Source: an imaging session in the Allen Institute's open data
# Inhibitory cells in visual cortex stay steady while a mouse works and surge when it stops

A mouse learning a visual task worked for about 27 minutes and then gave up. The inhibitory neurons in its primary visual cortex did not fall quiet. They began to erupt together in surges several seconds long, nearly as large as those that accompany running, although the animal seldom ran. Through all of this they kept reporting the gratings on the screen, and signalled each change as strongly as when the mouse was still collecting rewards.

One small set of cells stood apart. Lying mostly in and just below layer 1, they largely sat out the surges and fell for several seconds after a drop of water. This session thus shows three things sharing one inhibitory network: a large signal about the animal's state, a small but dependable signal about the screen, and a superficial group that follows a course of its own.

## The circuit and the experiment

Cortical inhibition comes from several families of cells. Parvalbumin cells restrain the cell bodies of excitatory neurons, and somatostatin cells restrain their dendrites. VIP cells mainly inhibit other inhibitory cells. Neurogliaform cells and their relatives, common in layer 1, supply slow inhibition where long-range inputs arrive. Running can raise activity in parvalbumin, somatostatin and VIP cells alike during visual stimulation (Pakan et al., 2016, eLife).

Here the calcium indicator jGCaMP8s was expressed across inhibitory cells, so the families are mixed and cannot be named. The recording followed 831 cells for an hour in a six-month-old female, head-fixed on a running wheel. They lay in eight planes, 41 to 268 µm deep, in a column 400 µm wide, each sampled 10.7 times a second. Activity is given as ΔF/F, the percentage by which fluorescence exceeds a cell's baseline. Differences are given in percentage points.

The mouse was at an early stage of change-detection training. A grating appeared for 0.25 s every 0.75 s and now and then turned by 90°. Licking promptly after a change earned water. There were 4,796 flashes and 326 changes, 27 of which came with free water.

In the first 27.5 minutes the mouse caught 47 of 114 ordinary changes, with a median reaction time of 0.53 s. It was using its eyes: it licked after 42% of changes and 9% of comparable repeats. It then caught none of the remaining 185, though it still licked at 14 of 18 free drops. Below, "working" means the 20 minutes of the first period in which licks came less than 15 s apart, and "pauses" means the other seven. The mouse ran for only 1.6 minutes in all.

## 1. Nearly the whole network surges, with or without running

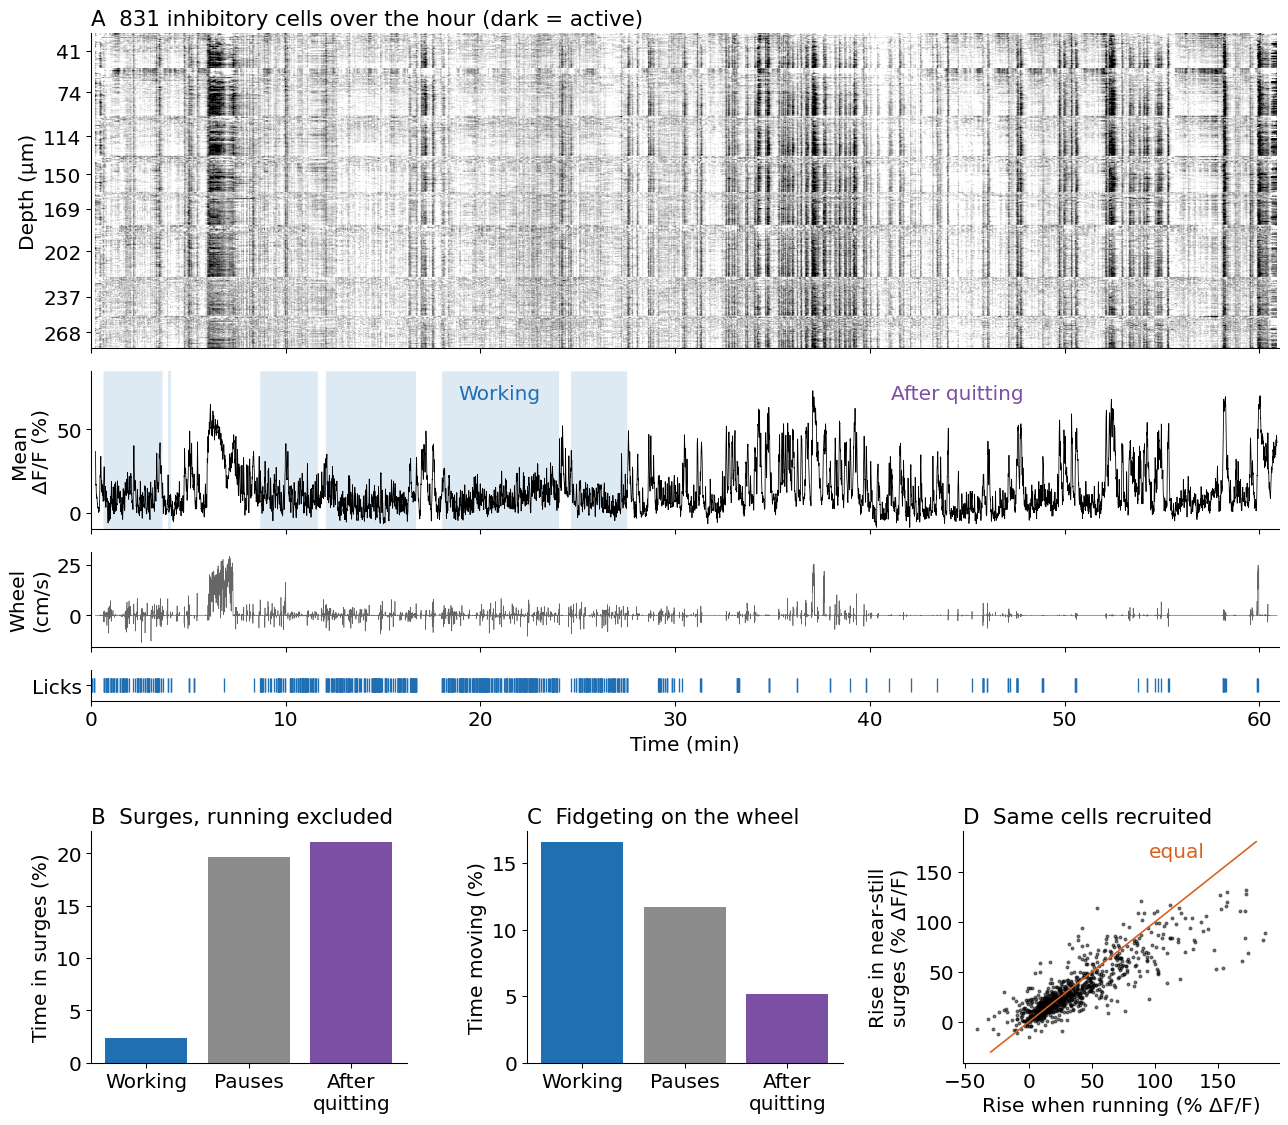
The dark vertical stripes in panel A are surges, episodes in which the population mean stayed above 25% ΔF/F for more than a second. There were 116, and only six included running. The others lasted a median of 3.4 s, and the longest lasted 23 s. Mean activity in them was 37%, against 6% in quiet periods. Fully 94% of cells took part, at every depth, and only 12 cells were reliably suppressed. The median cell rose by 24 points. By comparison, a typical visually excited cell answered a flash with about 4.

Most surges came with some small shift of the wheel, but the movement could be tiny. In 33 of them the wheel travelled less than a centimetre and the mouse did not lick. These near-still surges recruited the same cells as running did, in much the same proportions (correlation across cells 0.85, panel D). The median cell rose by 25 points in them and by 27 during running, although surges are large by definition and the cells most driven by running rose less in them.

The surges belong to the cells themselves. Before any background correction, cell bodies brightened by 16% and the surrounding mesh of fibres, the neuropil, by 11%. A shift of focus should brighten some cells and dim others, which is not the pattern here.

The likely cause is a wave of arousal, perhaps carried by acetylcholine or noradrenaline and by the extra excitation that comes with them. Inhibitory subtypes that fire more in aroused states tend to carry more excitatory acetylcholine receptors (Bugeon et al., 2022, Nature). In this mouse, much of what would be called a running response needed no running. Pupil and face measurements were not available, however, so whisking or changes of posture may have accompanied the surges.

## 2. Surges are rare while the mouse works

With running set aside, surges filled 2.4% of working time, 20% of the pauses and 21% of the time after quitting (panel B). The pauses were interleaved with work, so slow drift or satiety alone cannot explain the difference. Sliding the activity against the behaviour 2,000 times never produced working periods so calm. Between surges, the median level was about the same during work and after quitting, at 8% and 7%. What work lacked was the large excursions.

The amount of movement points the wrong way to explain this. The working mouse fidgeted on the wheel 17% of the time, against 5% after quitting (panel C). Movements of similar size also had different companions. A wheel shift of 0.5 to 2 cm came with a rise about four times as large after quitting as during work.

Surges sometimes marked the moment of stopping, though the cases are few. One came within five seconds after 3 of the 6 lick bouts that ended a spell of work, and after only 13 of the 199 bouts within a spell. One of the three followed the final reward that the mouse earned.

In other mice, good performance goes with intermediate and unusually steady pupil size and movement (Hulsey et al., 2024, Cell Reports). The calm seen here may be the cortical side of that steadiness. The disengaged animal seems to swing between rest and restlessness. Whether a surge interrupts work, or stopping work releases a surge, cannot be decided from this session.

## 3. A superficial group falls after water

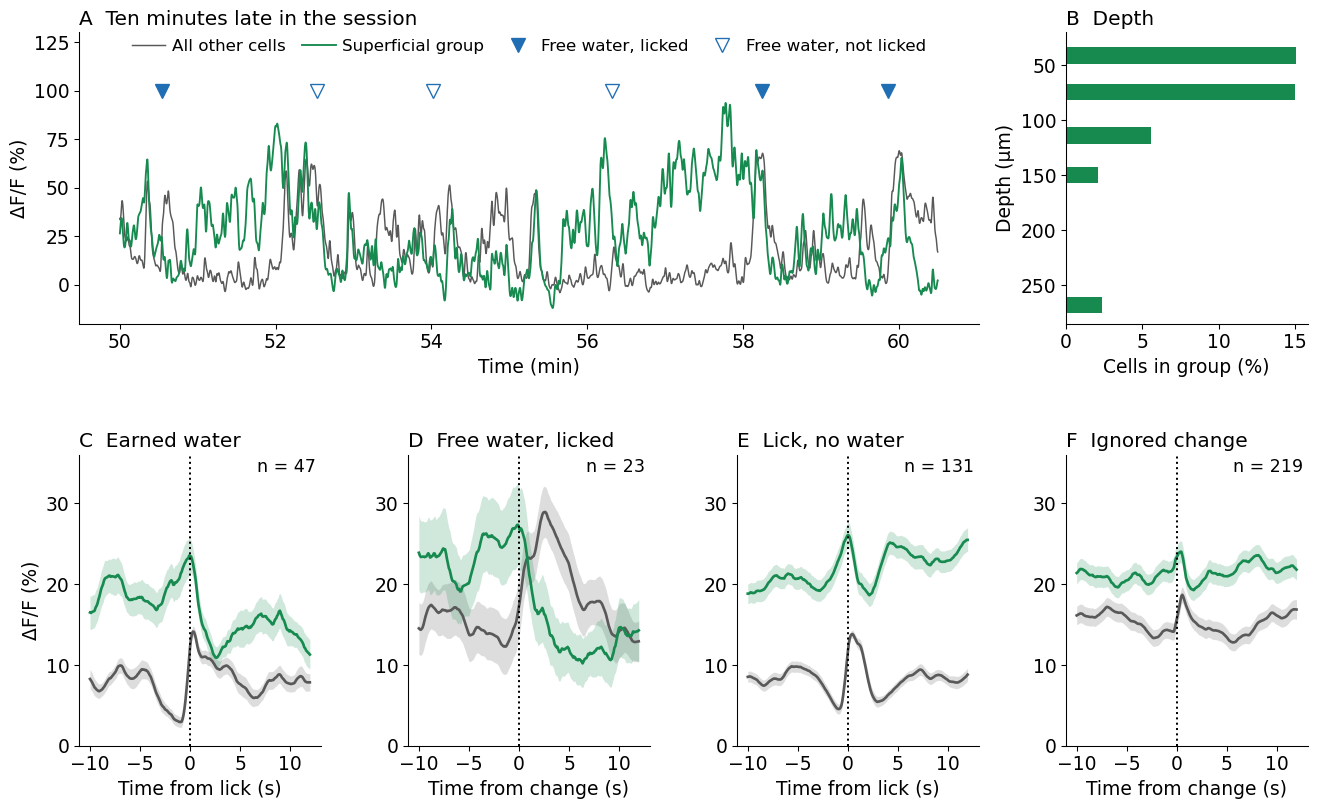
Forty-three cells rose and fell together on a schedule of their own. Nearly nine in ten lay within 114 µm of the surface, and they made up about 14% of the cells in the top two planes (panel B). Their mean correlation with each other was 0.49, against 0.10 with other superficial cells. Largely the same group emerged from each half of the session taken alone. Its members were scattered across the field. Few had an orientation preference, and the median member gained less than 2 points during surges.

Water lowered this group. Two to six seconds after an earned reward, it was down by about 7 points (panel C). After free water that the mouse licked, it was down by 13 (panel D). In each case at least 42 of the 43 cells fell, and the group was still low ten seconds later. Licks that brought no water left it slightly higher, and ignored changes left it where it had been (panels E and F). The fall was present in the uncorrected fluorescence of the cell bodies while the neuropil around them changed little.

The rest of the network did not share the fall. Around an earned reward it dipped to about 4% before the lick, peaked briefly, and settled back to its usual 8 to 9%. Free water raised it by 11 points, mainly after the mouse had quit.

The group also tended to climb when nothing was happening, as in the long rise around minute 57 in panel A. Across ten spells of stillness longer than 30 s, it went from 12% early in the spell to 26% some 20 to 30 s in. This evidence is weaker. Much of the climb was recovery from a low start, since the group averaged about 21% both during work and after quitting.

Other work offers candidates. One neurogliaform subtype and a putative layer 1 VIP type are most active in resting, synchronised cortex (Bugeon et al., 2022). Most VIP cells, by contrast, are excited by reward (Szadai et al., 2022, eLife). One guess is that these are rest-preferring neurogliaform cells, turned down by reward-activated inhibitory neighbours or by acetylcholine. Their withdrawal could open the uppermost dendrites of excitatory cells to feedback for several seconds after a success. The signal need not be about reward as such, because rewarded bouts held three to four times as many licks, and water also rouses an animal. The group even fell, by 19 points, after the four free drops that drew no prompt lick, so the sound or touch of a delivery may be enough.

## 4. A repeated grating evokes a late peak and a rebound in the calm network

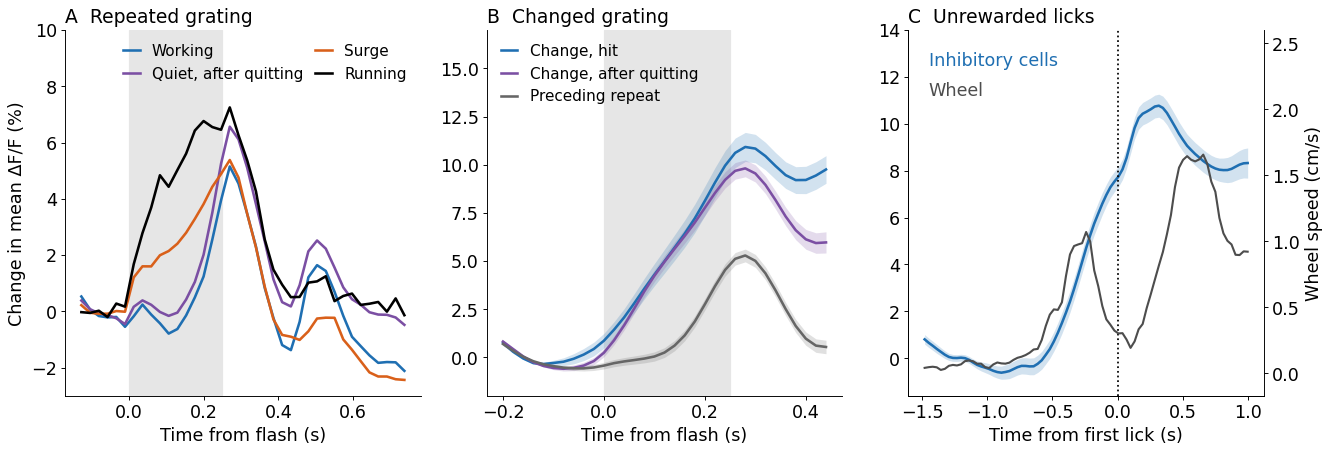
Outside surges, a repeated grating did not produce one simple response (panel A, where grey marks the flash). The population gave a small blip at onset, sagged, and peaked about 0.27 s after onset. It then dipped and rebounded near 0.5 s, a quarter of a second after the grating had gone. The three crests were about 0.24 s apart, as in a rhythm near 4 Hz. The rebound was reliable in 42% of cells and appeared at every depth. It was also in the neuropil, from which cells may borrow part of it.

Surges and running reshaped this response. In the first 0.15 s, activity stayed near its pre-flash level during work, but rose by about 2 points during surges and 3.6 during running. Measured from the dip before it, the rebound shrank from about 3 points during work to 1 or less in surges and running. The change was graded: the higher the background activity, the earlier the response and the weaker the rebound. Unexpectedly, the working cortex answered much as it did in the quiet stretches after quitting. Being engaged in the task did not make it resemble the cortex of a running mouse.

Familiar stimuli are known to evoke a roughly 5 Hz oscillation in mouse visual cortex, along with reduced firing at stimulus onset (Gao et al., 2021, Journal of Neuroscience). The pattern here may be the same phenomenon, perhaps a volley of inhibition that silences the circuit and is followed by a rebound. Arousal could damp it by keeping cells depolarised. There is a rival reading, though. The flash itself lasts 0.25 s, so responses to its onset and offset could contribute to the spacing, and one flash duration cannot separate them from a true oscillation.

## 5. The change signal outlasts the mouse's interest

A new orientation evoked the early response that repeats lacked (panel B). In the first 0.15 s, a change raised the population by 3.8 points on hits, whereas the preceding repeat raised it by almost nothing. After the mouse had quit, changes still raised it by 3.7 points. Changes missed during active licking gave 2.8, not reliably less than hits.

The response needed no action. On 135 changes with no licking or wheel movement, 21% of cells individually responded more than to the preceding repeat, and almost none responded reliably less. The early population pattern separated held-out changes from repeats with a score of 0.97 on hits and 0.95 after quitting, where 0.5 is chance and 1 is perfect. Orientation could be read from single flashes about 98% of the time in both periods. A trace of the old grating lingered after a change, but the rise evoked by the very first new flash identified its orientation about as well.

The simplest mechanism is adaptation. Inputs tuned to the repeated grating weaken, and a new orientation recruits rested ones. Every change here was a right-angle turn, so adaptation cannot be told apart from surprise. Either way, the evidence the mouse needed was still present in these cells. Its failure to respond probably arose beyond this circuit, in motivation or in the use made of the signal.

## 6. Before a mistaken lick, the cells accompany the body

The mouse began 129 bouts of licking well away from any change and outside running. Inhibitory activity sagged for about two seconds, then started to climb about half a second before the tongue reached the spout (panel C). Before contact, 47% of cells were reliably raised above that lull. They were found at all depths.

This might look like a decision forming, but the body was moving too. A twitch of the wheel reached half height 0.40 s before the lick, and the cells did so 0.1 to 0.2 s later. The slow calcium signal could produce that lag by itself, so the order is uncertain. In bouts with no preceding wheel movement, the early rise was still present, at a little over half the size. A movement-related input, or feedback from the moving body, is a plausible source.

The flashes preceding these licks carried almost none of the change pattern, about 5% of its normal size and indistinguishable from zero. There is thus no sign that the circuit had falsely reported a change. Background activity was lower before hits than before misses during active licking, 2% against 8%. That difference was no longer reliable once recent licking, movement and time in the session were allowed for.

## 7. Depth divides the work, and sideways distance hardly matters

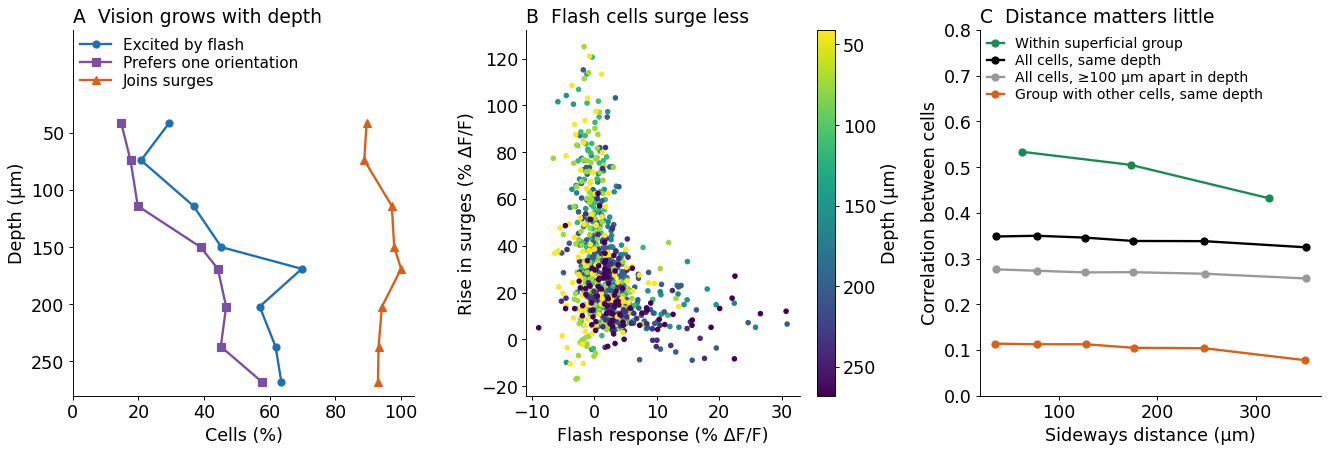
Overall, 47% of cells were excited by the repeated flash and 35% preferred one orientation. Both properties grew with depth (panel A). In the top two planes, 25% were excited and 16% had a preference. In the bottom two, the figures were 63% and 51%. Deeper cells stood out less from the flash-driven neuropil, but the gradient survived subtracting it in full (16% against 43% excited). It probably reflects a shift from layer 1 cells, fed by long-range inputs, to parvalbumin and somatostatin cells that pool local visual activity.

Preferences were lopsided, with 206 cells favouring one orientation and 85 the other. Some cells also distinguished gratings turned by 180°, which should differ only in where the stripes fall. This was true of 26% of cells for one orientation but only 4% for the other. A guess is that sideways eye movements blur the position of vertical stripes while sparing horizontal ones.

A quarter of the cells had no clear net response to flashes, orientation or changes. They were far from idle. Of these, 95% joined the surges, rising by a median of 35 points, twice the 18 of flash-excited cells. Across the population, strong visual responses went with weak surges (rank correlation −0.41, panel B). Complete indifference to the screen was rare, however. All but 27 cells carried at least a faint flash-locked ripple, some of which may be borrowed from the neuropil.

Cells in one plane fluctuated together almost equally whether they were less than 50 µm apart or more than 300 µm apart, with correlations of 0.35 and 0.33 (panel C). Cells separated by at least 100 µm in depth correlated at about 0.27. Beyond the population-wide signal there was only a small local component, falling from 0.06 to 0.03 with distance. Group membership mattered much more. A cell in the superficial group resembled a fellow member over 250 µm away (0.43) far more than a non-member next door (0.11). Such resemblance defined the group, but the contrast held when members were picked in one half of the session and compared in the other. This is what one would expect if widely spreading inputs select their targets by cell type.

## What this session leaves open

These results come from one hour in one mouse, with a single episode of quitting and little running. They cannot show what learning has changed. Calcium is an indirect measure of firing, and excitatory cells were not recorded, so a surge of inhibitory activity need not mean that the cortex was suppressed. It may be keeping pace with a surge of excitation. Visual responses also began implausibly close to the logged flash onset, so absolute latencies may be up to about 0.1 s too short. The spacing of the crests and the comparisons between states are unaffected.

The clearest prediction concerns the superficial cells that fall after water. If they are a true cell type, they should share a molecular identity and reappear as a group on other days of training.

